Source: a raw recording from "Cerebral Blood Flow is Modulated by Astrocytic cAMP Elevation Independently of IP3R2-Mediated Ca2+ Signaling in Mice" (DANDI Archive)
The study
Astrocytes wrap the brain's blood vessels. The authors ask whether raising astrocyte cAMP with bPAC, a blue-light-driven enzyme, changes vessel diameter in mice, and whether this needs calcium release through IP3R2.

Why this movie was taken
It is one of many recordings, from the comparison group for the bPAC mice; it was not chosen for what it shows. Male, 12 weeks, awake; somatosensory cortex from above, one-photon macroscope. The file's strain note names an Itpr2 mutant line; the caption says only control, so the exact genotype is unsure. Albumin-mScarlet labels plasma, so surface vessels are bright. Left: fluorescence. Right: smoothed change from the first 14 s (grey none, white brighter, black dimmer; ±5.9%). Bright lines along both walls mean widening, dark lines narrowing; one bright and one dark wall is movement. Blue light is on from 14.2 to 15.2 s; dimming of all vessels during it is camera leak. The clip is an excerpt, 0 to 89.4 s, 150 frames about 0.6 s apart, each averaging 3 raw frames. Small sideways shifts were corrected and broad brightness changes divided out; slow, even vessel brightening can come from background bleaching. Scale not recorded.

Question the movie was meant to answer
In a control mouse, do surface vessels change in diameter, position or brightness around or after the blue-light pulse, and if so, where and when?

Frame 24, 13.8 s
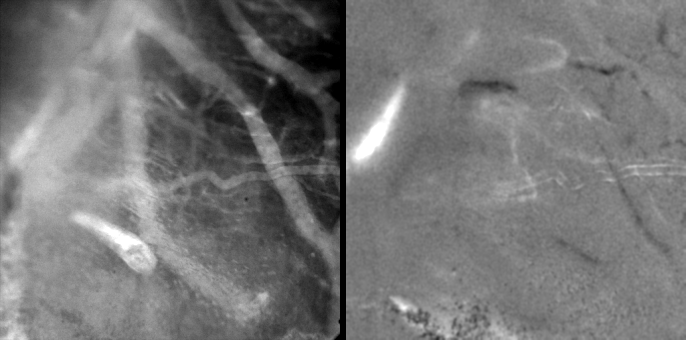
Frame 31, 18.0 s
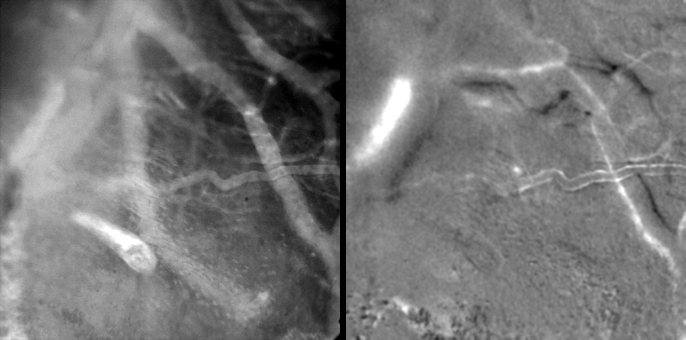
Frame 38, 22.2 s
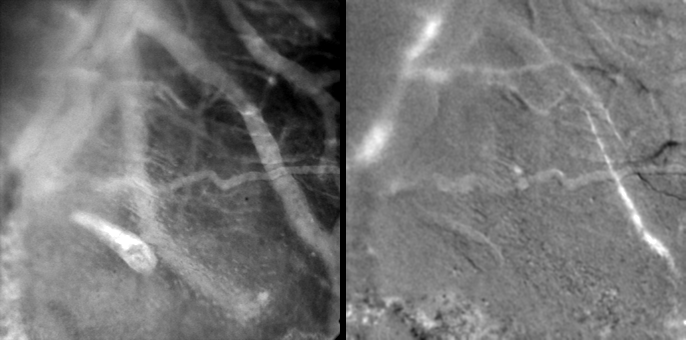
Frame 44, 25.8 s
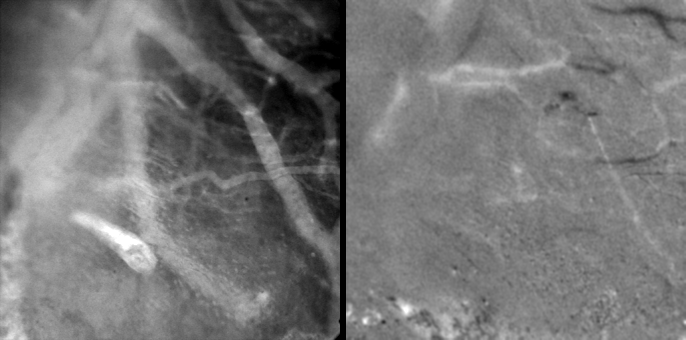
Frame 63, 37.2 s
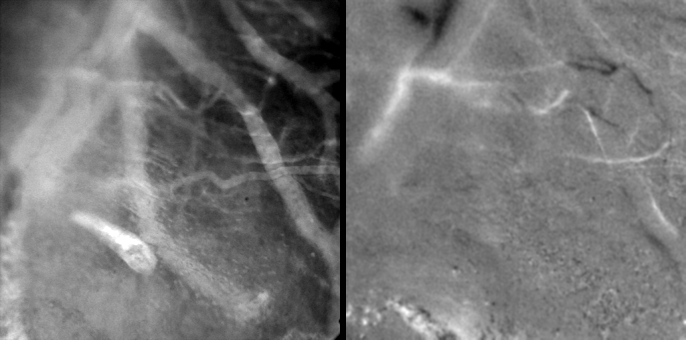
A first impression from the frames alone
The far trunk seems to switch between two inflow states, with an outer-end bright band plus a dark flank during dilations. Frames: at 12.6 to 20.4, 49.8 to 51.0 and 84.0 s, bright blood occupies the outer stretch, with a parallel dark flank, while the tributary is dark. At 33.0 to 37.8, 43.2 and 63.6 to 66.0 s, the bright signal is instead continuous with the junction and tributary. At 12.6 to 15.0 s the bright front advances from the outer end toward the junction, opposite to the earlier drift. At 22.2 s the band splits into an outer remnant and a segment beyond the junction. Inference: competing inflows may move a flow divide along the trunk, perhaps with true reversal when arteriolar tone falls. Tone-gated reversal in a pial vein would be unusual.

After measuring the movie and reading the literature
One apparent flow reversal in a surface vessel
In one awake control mouse, bright plasma-rich blood that mostly drifted one way along a blurred surface vessel once ran the other way, waited about six seconds at a branch point and then drained back, which suggests, but does not prove, a brief reversal or stall of flow.

What is missing comes first. Flow direction was not measured by line scans, the 5 Hz raw file was not available, and depth is unknown. The result rests on one clean event in one vessel of one mouse.

The bright band is not the whole wide trunk. In the raw panel it is a thinner vessel, about 15 pixels across, with its own branch, lying along one edge of a broad blurred trunk. The dark flank lies on the trunk's far edge, so it belongs to a neighbouring, probably deeper vessel. It follows arteriole diameter (rho -0.68) but marks no flow divide; dividing out broad brightness may deepen it.

Albumin-mScarlet labels plasma, so moving patches probably report plasma-rich and cell-rich blood. Usually they drift outward from the junction: 20 of 25 usable frame pairs. At 12.6 to 14.4 s a bright edge ran inward at constant speed (r 0.99 over 22 positions), stopped at the junction for about six seconds, then cleared from the junction end, outward. Lines a little further to either side show no such edge, and tissue moved at most 0.10 pixels then. Reflux, stasis and return is the simplest reading, inferred rather than shown. A plasma layer spreading along the vessel roof remains possible.

Could processing have made it? Sideways correction and brightness division cannot easily make an edge confined to one vessel, and it is in the fluorescence panel as well as the change panel. Averaging three raw frames could alias faster flow; that is less likely for a single edge but not excluded. The excerpt stops at 89.4 s, which limits the event count.

The larger claim fails or stays open. Outer end and tributary do not alternate (rho -0.02; both bright in 51 frames), although the tributary does dim in dilations. The band was bright in 3 of 4 dilations, with a clean inward front in 1, a slow one in 1, no resolvable direction in 1 and none in 1. None of the 5 inward pairs fell in a dilation above 10%, but only one usable pair did. The correlation with diameter falls from 0.56 to 0.29 without the first event. The front preceded the light by 1.6 s.

No second clean front was seen in 5 other movies, where direction was mostly untestable.

The nearest paper opened reports dural constriction on locomotion; another reports early haemoglobin loss in meningeal veins. Neither measures direction. What is left as new is this single apparent reversal. Two-photon line scans would settle it.

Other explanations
(a) Fixed flow direction with a plasma-rich layer spreading along the vessel roof, or a stream changing depth. Not excluded. For: one-photon signal has no depth. Against: constant edge speed and clearing in reverse order. About 0.2.
(b) A compressible vein refilling from its outer end. Width of the added signal grows only 13.5 to 18 px; it would itself be brief reverse filling. About 0.1.
(c) Motion or focus change. Lateral shift at the front at most 0.10 px, but focus was not measured. Shifts reach 0.58 px (skull) and the motion proxy is high in frames 83-95 and 144, so later episodes are weaker. About 0.05 for the first.
(d) Temporal aliasing of faster flow by 0.6 s frames: cannot be excluded without the 5 Hz file; it is less likely for one non-repeating edge. About 0.1.
(e) Dark flank as a flow divide. Not supported: it is on the trunk's far edge, about 28 px from the axis. A halo from dividing out broad brightness may add to it: flank versus band given diameter is -0.56, flank versus diameter given band is -0.62. Part is therefore not explained by the band, and narrowing or displacement of the trunk fits.
(f) Two competing inflows. The predicted opposition is absent overall (rho -0.02), although the tributary does dim in dilations.

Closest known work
Nearest opened: PMC4181491 (abstract, opened in full): in awake mice most dural vessels constrict on locomotion (-11%) while pial arteries (+20%) and veins (+7%) dilate. Same: dural and pial vessels behave oppositely. Differs: diameter, not direction.
PMC11931294 (opened, passages): early haemoglobin fall in draining and meningeal veins at locomotion onset. Differs: no moving fronts or direction.
PMC10487464 (opened, passages): same albumin-mScarlet, thinned-skull macroscope method; arterioles widen in control mice too. Differs: no venous flow.
PMC4605724 (not opened, abstract only): venular flow under red-cell aggregation in rat muscle. Differs: different organ and condition.
Left as new: one apparent inward run, stall and return of plasma-rich blood in a surface vessel of an awake mouse. Searches 15, 28, 32, 34 found no such report in healthy mice; retrograde venous drainage appeared only for clinical fistulas. The search covers titles and abstracts of open papers only.

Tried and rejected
Two-state model: outer versus tributary rho -0.02, 51 frames with both bright. Gating by dilation: pattern velocity versus diameter rho -0.16, p 0.44, n 25, though block matching recovered imposed shifts (median error 0); 0 of 5 inward pairs in dilation above 10%, 1 of 4 dilations with no bright band. Only 1 usable pair falls in dilation, so that test has little power. Band-dilation link without frames 20-39: 0.29. Third episode: slope sign changes with threshold. Light as trigger: front starts 1.6 s earlier. Motion: at most 0.10 px at the front. Correction of my earlier draft: shifts are not all under 0.5 px (0.58 px maximum, frames 82-95). A first registration script failed and was rerun.

